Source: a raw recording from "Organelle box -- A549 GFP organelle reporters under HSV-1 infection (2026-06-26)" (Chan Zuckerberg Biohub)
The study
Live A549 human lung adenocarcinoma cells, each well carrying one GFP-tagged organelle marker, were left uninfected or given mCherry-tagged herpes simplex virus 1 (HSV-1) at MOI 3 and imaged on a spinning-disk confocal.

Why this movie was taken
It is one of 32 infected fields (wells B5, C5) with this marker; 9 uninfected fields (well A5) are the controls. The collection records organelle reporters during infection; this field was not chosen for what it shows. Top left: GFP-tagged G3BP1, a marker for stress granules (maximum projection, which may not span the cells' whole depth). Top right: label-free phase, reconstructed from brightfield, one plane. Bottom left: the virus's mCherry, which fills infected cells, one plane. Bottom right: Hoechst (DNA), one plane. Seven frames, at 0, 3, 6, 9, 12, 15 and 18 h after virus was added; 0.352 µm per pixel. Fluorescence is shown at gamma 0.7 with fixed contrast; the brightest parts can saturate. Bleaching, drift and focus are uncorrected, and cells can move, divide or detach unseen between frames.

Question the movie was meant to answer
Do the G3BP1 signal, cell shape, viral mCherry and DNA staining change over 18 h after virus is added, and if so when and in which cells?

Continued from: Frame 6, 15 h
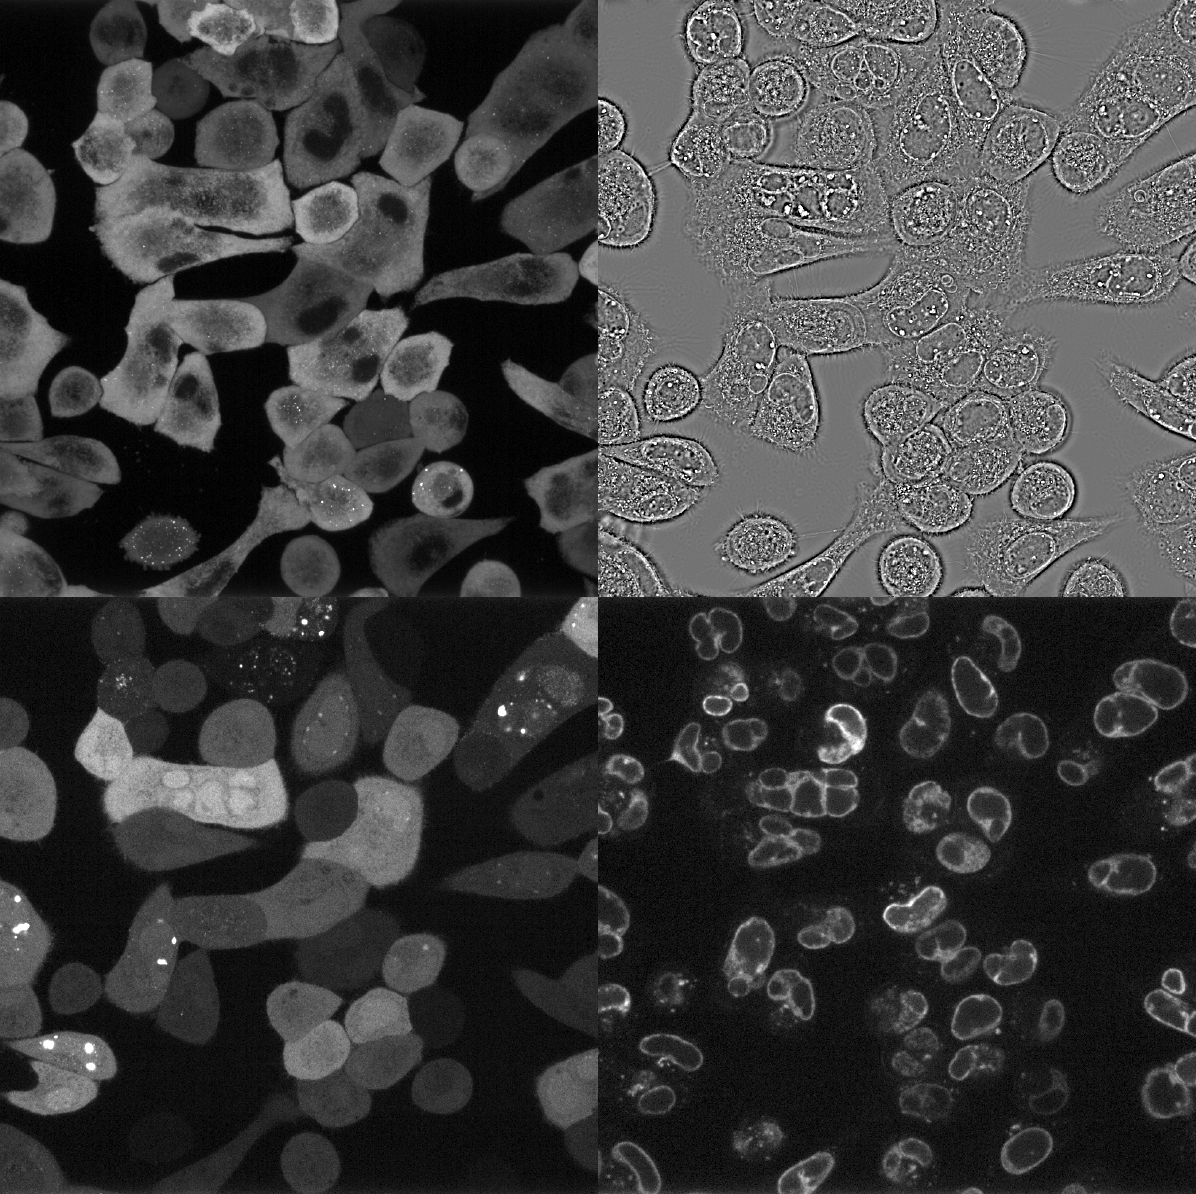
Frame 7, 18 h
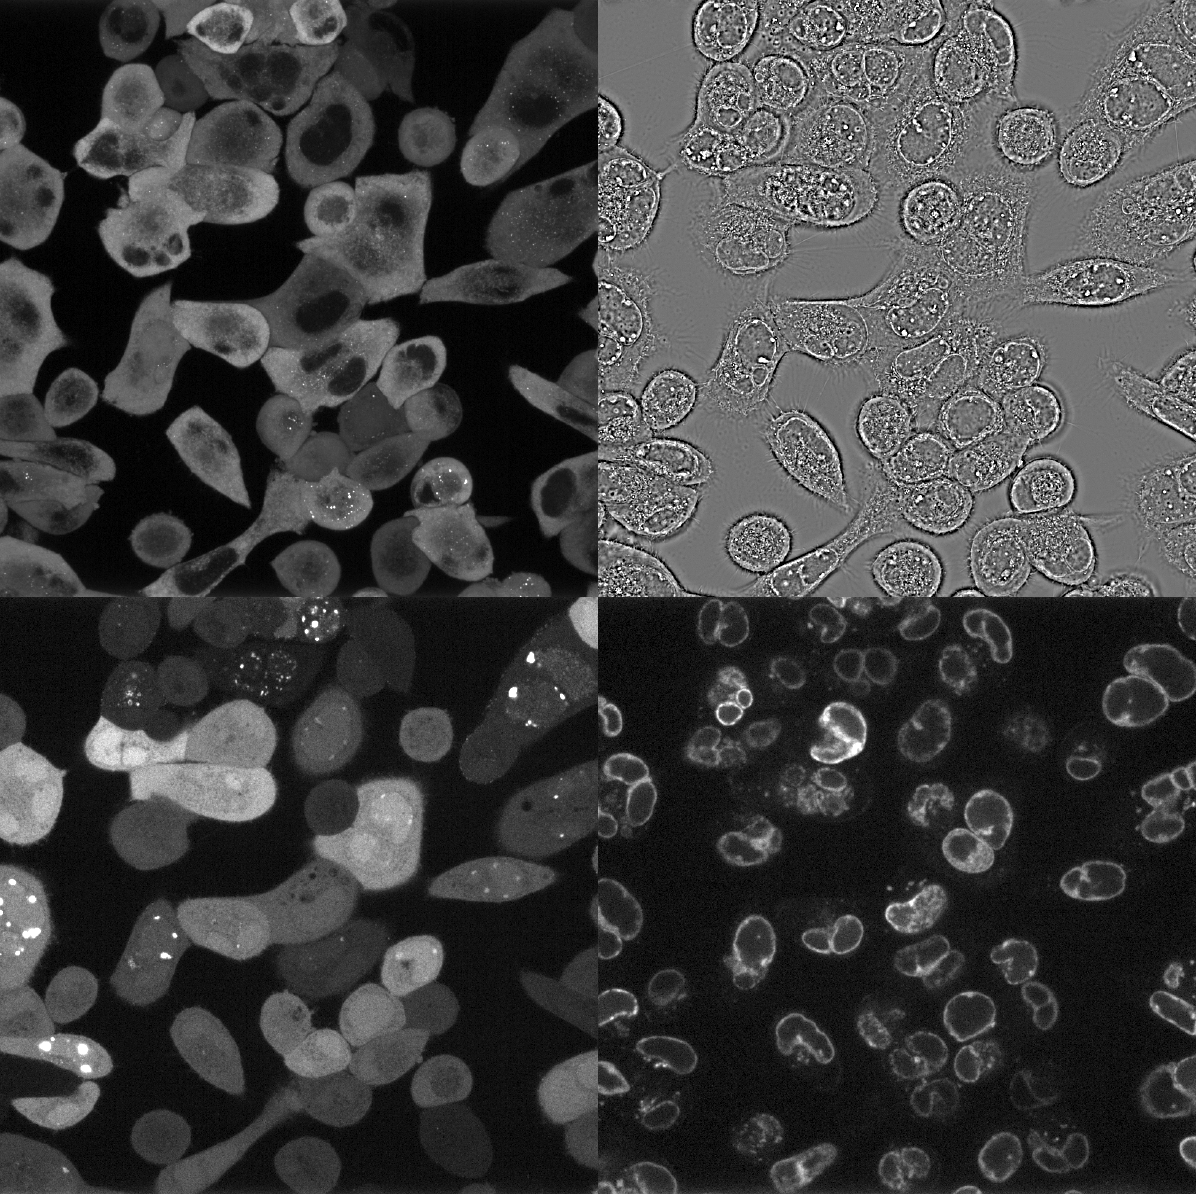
Late infection is now pulling cells in different directions, and the granule response is clearing in some cells while returning in others. The spiky oval cell loses its G3BP1 granules as its mCherry rises modestly, so they were transient. That fits viral countermeasures restoring translation, though dsRNA clearance or stress recovery would look the same. Two neighbouring rounded cells keep theirs despite moderate mCherry. In the multinucleate cell near the right edge, whose first granules had cleared by 12 h, many fine, dimmer G3BP1 specks reappear although its mCherry is still rising, and a large mCherry-positive cell above it shows some too. Suppression is therefore incomplete and a cell can condense G3BP1 more than once.

Nuclei in several strong expressers now hold more mCherry than the cytoplasm, as the multinucleate leader's did earlier. That leader has shrunk to a smooth oval, and most of its nuclear mCherry contrast and Hoechst rims have faded into patches. Its nuclei may be breaking down, or rounding may have lifted them from the focal plane. One flat cell below it loses G3BP1 exclusion, and about a quarter of its cytoplasmic G3BP1 signal, while its Hoechst rim persists, perhaps through a leaky envelope or loss of reporter.

A polygonal cell at upper right balls up, while the bright cell beside the leader flattens again. Most cells remain in place, without widespread lysis.

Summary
HSV-1 takes over these A549 cells unevenly, while G3BP1 granules, which can form when translation stalls, remain limited and reversible. At 0 h the sheet is nearly confluent, G3BP1 is diffuse and no mCherry is detectable. Cells begin drawing apart by 3 h, before viral protein is visible. At 6 h two cells clearly express mCherry, and about half a dozen cells without clear mCherry carry G3BP1 granules. By 9 h about two-fifths of cells are mCherry-positive, and Hoechst-poor nuclear centres with DNA rims are common, as expected when replication compartments push chromatin outward (PMC6832731). mCherry reaches almost every cell by 15 h. Early granules disperse, but new ones appear in about five cells at 15 h, and fine specks return at 18 h to a cell that had cleared its first set. Known HSV-1 countermeasures (ICP34.5, Us11 and vhs; PMC6821131) could explain this restraint, but the movie does not test them. Cell cover falls from about nine-tenths of the field to about six-tenths by 12 h and then holds, as some cells respread and others round up; most remain attached at 18 h without widespread lysis.

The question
All four change. mCherry appears at 6 h, spreads at 9 h and is nearly universal by 15 h. Hoechst shifts from filled nuclei to rims and crescents: hollow nuclei rise from about one in ten at 6 h to a third at 9 h and seven in ten from 12 h. Shape changes begin by 3 h, in many cells without detectable mCherry. G3BP1 granules appear in a minority, mainly at 6 h and again at 15–18 h, while the brightest mCherry cells stay mostly diffuse. In two uninfected fields, cells keep spreading and dividing, nuclei stay filled, G3BP1 stays out of interphase nuclei and only rare specks appear. This ties the retraction and nuclear hollowing to the infected wells. G3BP1 signal within cells falls about 40% here but at most about a tenth in those controls, so bleaching is not the main cause; reporter loss or altered cell thickness remain. The controls began sparser and in one other well, and sampling is every 3 h, so crowding or the inoculum could still contribute to the earliest rounding, and the movie cannot show that the virus suppresses granules.

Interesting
1. Granules can precede mCherry: at least two cells carrying them at 6 h lost most by 9–12 h and became mCherry-positive at 12–15 h, so they were probably infected early. This may mark a window before viral countermeasures, or stalled translation limiting mCherry. The puncta are only about half a micrometre across, so they could be small stress granules or RNase L-dependent bodies, which are the main G3BP1 foci in A549 cells given dsRNA (PMC7008361). The order of events is fairly certain; the cause and granule type are not. Frequent imaging with eIF2α-phosphorylation and PABPC1 staining, and PKR- and RNase L-knockout cells, would test it.

2. mCherry takes two forms: some cells turn the small specks of 9 h into large bright bodies by 15 h, whereas the multinucleate leader stays largely diffuse and concentrates mCherry in its nuclei. The difference is clear; it could reflect viral assembly, reporter aggregation or different infection stages. Some tagged versions of the capsid protein VP26 aggregate in nuclei, often without capsids (PMC3432071), but this reporter's fusion is not stated. Identifying the fusion, staining capsid proteins and ICP8, and correlative electron microscopy could distinguish these.

3. Several cells rounded by 9 h have respread by 15 h as mCherry rises, so rounding is not simply a step toward death. An early stress response followed by recovery, or stage-dependent adhesion control, could explain it. Uninfected cells show no comparable wave of rounding, which argues against imaging alone. I am confident of the respreading but not the cause; mock-inoculated and UV-inactivated virus controls with actin and focal-adhesion reporters would help.

